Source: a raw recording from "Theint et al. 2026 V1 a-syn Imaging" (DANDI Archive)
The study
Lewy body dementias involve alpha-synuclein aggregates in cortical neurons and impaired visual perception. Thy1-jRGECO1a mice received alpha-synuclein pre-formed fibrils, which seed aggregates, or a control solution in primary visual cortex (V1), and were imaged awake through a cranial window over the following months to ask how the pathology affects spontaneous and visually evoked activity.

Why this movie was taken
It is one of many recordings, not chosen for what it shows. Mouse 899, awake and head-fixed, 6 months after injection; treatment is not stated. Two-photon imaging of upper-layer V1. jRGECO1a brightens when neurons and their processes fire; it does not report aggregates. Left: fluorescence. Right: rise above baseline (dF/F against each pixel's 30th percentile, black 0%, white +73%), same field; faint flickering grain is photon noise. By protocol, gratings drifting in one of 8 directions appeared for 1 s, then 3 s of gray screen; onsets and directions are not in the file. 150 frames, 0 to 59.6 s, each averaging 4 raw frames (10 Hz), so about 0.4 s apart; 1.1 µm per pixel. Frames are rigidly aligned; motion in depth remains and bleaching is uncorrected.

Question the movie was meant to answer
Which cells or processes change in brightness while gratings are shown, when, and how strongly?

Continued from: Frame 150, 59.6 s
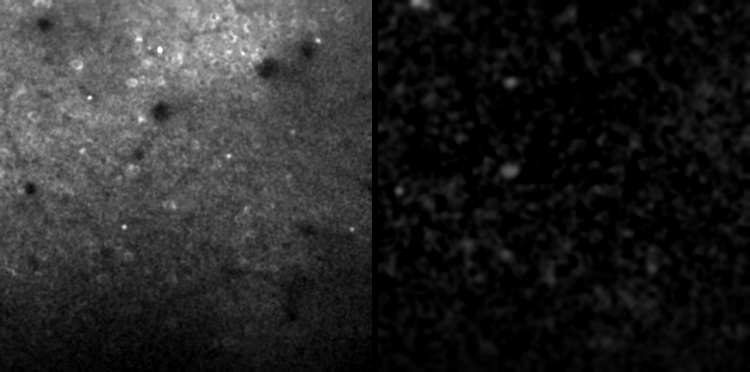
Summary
Excitatory neurons in upper-layer V1 receive shared input through the neuropil, while each soma fires according to its own tuning and state. Spikes admit calcium, jRGECO1a brightens, and the signal fades as calcium clears. Two kinds of activity are mixed here. Broad neuropil waves, for example at 2 to 3.6, 6.4 to 7.6, 10.8, 12.0, 24.0, 27.6, 34.4, 44.0, 49.6 and 55.6 s, alternate with near silence at an irregular rhythm. Similar waves occur in this mouse in front of a black screen, so they are largely not visual. On top of them, small groups of somata start together every 4 s, near 3.6, 7.6, 11.6 and so on to 59.6 s, and each group returns 32 s later: 4 and 36, 8 and 40, 12 and 44, 16 and 48, 20 and 52, and most clearly 24 and 56 s. Eight directions at 4 s each last 32 s, so direction-tuned responses to a fixed sequence best explain this. Fixed bright puncta do not dim in the collapses, and the losses are larger in bright tissue, which argues against stray light or laser changes; slight depth movement may affect individual weak cells. Large somatic events were somewhat fewer in the last 20 s, with bleaching uncorrected. Treatment is unknown, so nothing here can be assigned to synuclein pathology.

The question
The movie answers this in good part. Scattered ring-shaped somata change with the gratings, as inferred from timing. Population patterns in the eight pairs of onset windows 32 s apart correlate at 0.32 to 0.73, each the best or equal-best match available, while other spacings average 0.10 or less. Of 120 traced sources, 44 repeat at 32 s (correlation above 0.3) against a median of 2 at other delays. The repeat is present in another grating recording from this mouse and in one from a second mouse, and absent in this mouse's black-screen recording. Repeating cells usually rise within about 0.4 s of each 4 s onset and clear within one to two seconds. Examples are the soma right of the central vessel at 3.6 and 35.6 s, the lower-left soma at 8, 20, 40 and 52 s, and the group at 24 and 56 s. The strongest somata reach or exceed the 73% display limit; neuropil rises about 10 to 20%. Onset times and directions are still inferred, with about two presentations of each, so tuning curves cannot be measured, and many somatic bursts fall outside these onsets.

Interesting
1. The same neurons fire at 24 and 56 s, and eight sources respond at 8, 24, 40 and 56 s. Cells that repeat at 16 s may be tuned to orientation and respond to both opposite directions. I am confident of the 32 s repeat, fairly confident that it is the stimulus sequence, and unsure of the 16 s reading. Align to the stimulus log over the full recording and fit direction tuning.

2. Strong bursts and waves also occur between onsets. A soma above and left of the central vessel fires with a lower-right one at about 2, 11.2 and 21.6 s, spacings that are not multiples of 4 s. Recurrent input or arousal could bind them. I am fairly sure of the co-activity, but unsure of its cause. Compare gray-screen recordings and track pupil and running.

3. Small, intense spots stay bright throughout, with little matching dF/F. They could be lipofuscin or jRGECO1a trapped in lysosomes, where it forms bright, poorly responsive puncta that colocalize with LAMP-1 [PMC4846379] and accumulates in Thy1-jRGECO1a mice too [PMC6181368]. I am sure they persist, but unsure of their identity. Compare emission spectra, then stain for lysosomes and, separately, phosphorylated synuclein.

